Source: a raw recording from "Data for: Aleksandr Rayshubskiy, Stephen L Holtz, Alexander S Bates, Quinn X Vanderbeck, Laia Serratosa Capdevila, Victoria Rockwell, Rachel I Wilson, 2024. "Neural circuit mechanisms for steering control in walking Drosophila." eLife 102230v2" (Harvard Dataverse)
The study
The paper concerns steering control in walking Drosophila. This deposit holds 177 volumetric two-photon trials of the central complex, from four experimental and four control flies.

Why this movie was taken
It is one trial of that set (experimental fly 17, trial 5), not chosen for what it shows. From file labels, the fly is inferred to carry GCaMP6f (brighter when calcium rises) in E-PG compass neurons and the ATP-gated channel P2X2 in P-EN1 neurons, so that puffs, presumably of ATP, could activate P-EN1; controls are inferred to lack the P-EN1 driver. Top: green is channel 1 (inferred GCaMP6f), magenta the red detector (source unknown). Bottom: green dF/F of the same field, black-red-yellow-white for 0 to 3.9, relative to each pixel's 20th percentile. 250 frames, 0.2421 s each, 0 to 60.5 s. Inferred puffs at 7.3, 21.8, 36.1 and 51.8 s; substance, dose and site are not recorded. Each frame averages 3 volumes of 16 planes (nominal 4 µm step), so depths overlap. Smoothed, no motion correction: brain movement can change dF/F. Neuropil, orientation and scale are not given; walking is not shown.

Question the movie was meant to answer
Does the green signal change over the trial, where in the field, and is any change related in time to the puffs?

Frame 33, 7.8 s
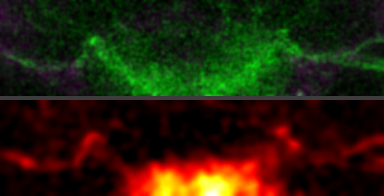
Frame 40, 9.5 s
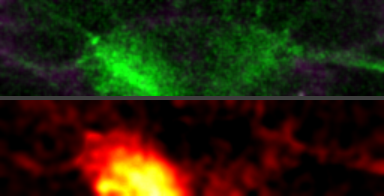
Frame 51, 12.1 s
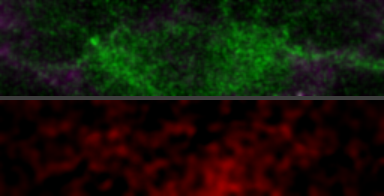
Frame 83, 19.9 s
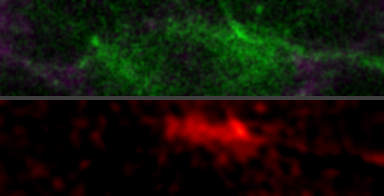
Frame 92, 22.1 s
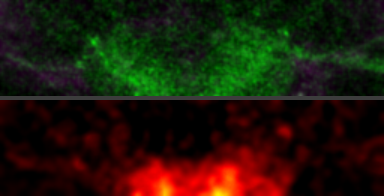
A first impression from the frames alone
Two-phase puff response: a fixed early surge, then a second peak about 2 s after the puff at a variable site. Seen: the early peak is at the cropped margin about 0.6-1.2 s after the puff. Activity then dips or moves, and a second strong patch is present at 9.5 s (opposite half, after both halves had faded at 9.2 s), about 24.3 s (far margin), 38.1 s (forked-tract half, strong again after dimming) and 53.7 s (opposite half). These fall about 1.9-2.5 s after their puffs. Simple GCaMP6f decay cannot produce a renewed rise. Inference: the second phase could be a recurrent network rebound, inhibition wearing off, or the compass following a turn that the stimulation evoked. The last would link the imposed bump error to steering. After puff 2 the second phase is a shifted, fading bump rather than a clear re-rise, so the pattern is not uniform.

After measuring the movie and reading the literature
Second glow is mostly the compass bump moving
After each of four puffs the fly's compass activity flared at one fixed spot, and within about two seconds the brightest activity moved elsewhere, so the apparent second response is mostly the known movement of the compass bump, although one or two of the four puffs also brighten slightly again for a reason that was not settled.

Some evidence is against my reading, and one test cannot be run. Walking is not shown, so whether the fly turned is untested. The cropped view does not fully explain the re-rise after puff 1, puff 3 brightens again in the same half, and one other movie (fly19 trial 10) shows late whole-frame peaks after 4 of 6 puffs, above its random-time rate of 0.23.

Compass (E-PG) neurons normally hold one bump of activity in the ellipsoid body, its position standing for heading. The first reader saw an early surge and then a second patch about 2 s after each puff, and proposed rebound, release from inhibition, or the bump following an evoked turn.

The patches are real. In 4 of 4 puffs activity first goes to nearly the same angle (about 290-305 deg), peaking just under 1 s later. In 3 of 4 (puffs 1, 2 and 4) it then moves: new sectors brighten while the first ones dim, and early and late patterns correlate only 0.13-0.26. Puff 3 correlates 0.74 and is at best partial.

A second peak in total is inconsistent. The sector mean shows it in 1 of 4 puffs at all thresholds; other measures give 0 to 2 of 4. The average decays in one phase, which is the reader's refutation criterion. Across experimental movies, late sector-mean peaks at 4x noise follow 2 of 17 puffs, against 5 of 15 in controls.

Imaging geometry contributes. Each frame averages volumes and projects depth, and the evoked site is cut by the lower edge. Removing more rows enlarges the re-rise. But an assumed-ellipse model allows at most 1.21x for puff 1, where 1.40x was measured, and 1.24x for puff 3 (1.25x measured) only without decay. Projection could also hide parts of the bump in depth; I could not test that. Frame drift is subpixel.

The source paper (PMC12279373, opened) reports the sequence: ATP on PEN1 makes the bump jump, usually to the same place within an experiment; the fly typically makes a compensatory turn, usually 1.0-1.5 s later; the bump returns in 40% of trials, with variable delay. That makes turning the best supported of the reader's causes, by inference. Return is suggested after 2 of 4 puffs here, from weak pre-puff bumps.

What is left as new is only the small re-rise in one or two puffs of one movie. Bump amplitude rising with turning speed (PMC5440168) might explain it; rebound is not excluded. I claim relocation for these three puffs, not for the dataset, and score it low.

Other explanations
Real gain in total during the switch (rebound, released inhibition, or amplitude rising with turning speed), about 15%. For: puff 1 rises 1.40x against 1.21x allowed by crop geometry; puff 3 re-rises in the same half; fly19 whole-frame 4 of 6. Against: puff 2 none, puff 4 only 4%; late sector-mean peaks are no commoner in experimental flies than controls. PMC5440168 reports E-PG bump amplitude rising with rotational velocity, so a gain need not be rebound.
Crop alone, about 5%: crop test shows it exaggerates re-rises, but it is too small for puff 1 and does not explain one-half-to-other switches.
Second dose or delayed ATP, <3%: no pulse logged; puffs 1, 2 and 4 do not relight the same site. Puff 3 does brighten in the same half.
Brain movement, <2%: subpixel shifts.
GCaMP6f decay alone: excluded for local rises; compatible with total after puff 2 and nearly puff 4.

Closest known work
Nearest, opened: PMC12279373 (the source): same experiment; bump jump to the same place, turn usually 1.0-1.5 s later, return in 40% of trials. Left as new: only the small, inconsistent re-rise in total.
PMC5440168 (opened, Turner-Evans 2017): P-EN activation excites E-PG ex vivo; E-PG bump amplitude scales with rotational velocity. Differs: no P2X2 puffs or late phase in passages read.
PMC10881393 (opened, passages): goal-directed heading after FC2 stimulation; not P-EN puffs.
Green et al. 2019, cited by the source as the original method and jump/return result: not identified or opened. I tried two ids from memory (PMC6320684, PMC7688015), intended as Green 2017 and 2019; neither was in the open collection. Known only through the source's citation.
PMC10881397: abstract opening only.

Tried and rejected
A general second peak in total: not supported by sector mean; the same finder found all four first peaks here. It is threshold- and measure-dependent. Departure time as a puff-locked marker: experimental 1.7-5.7 s or none, controls 1.1-4.9 s, so not specific. Crop as full explanation: fails for puff 1. Drift, duplicates, saturation: rejected. First script failed on an import, rerun.

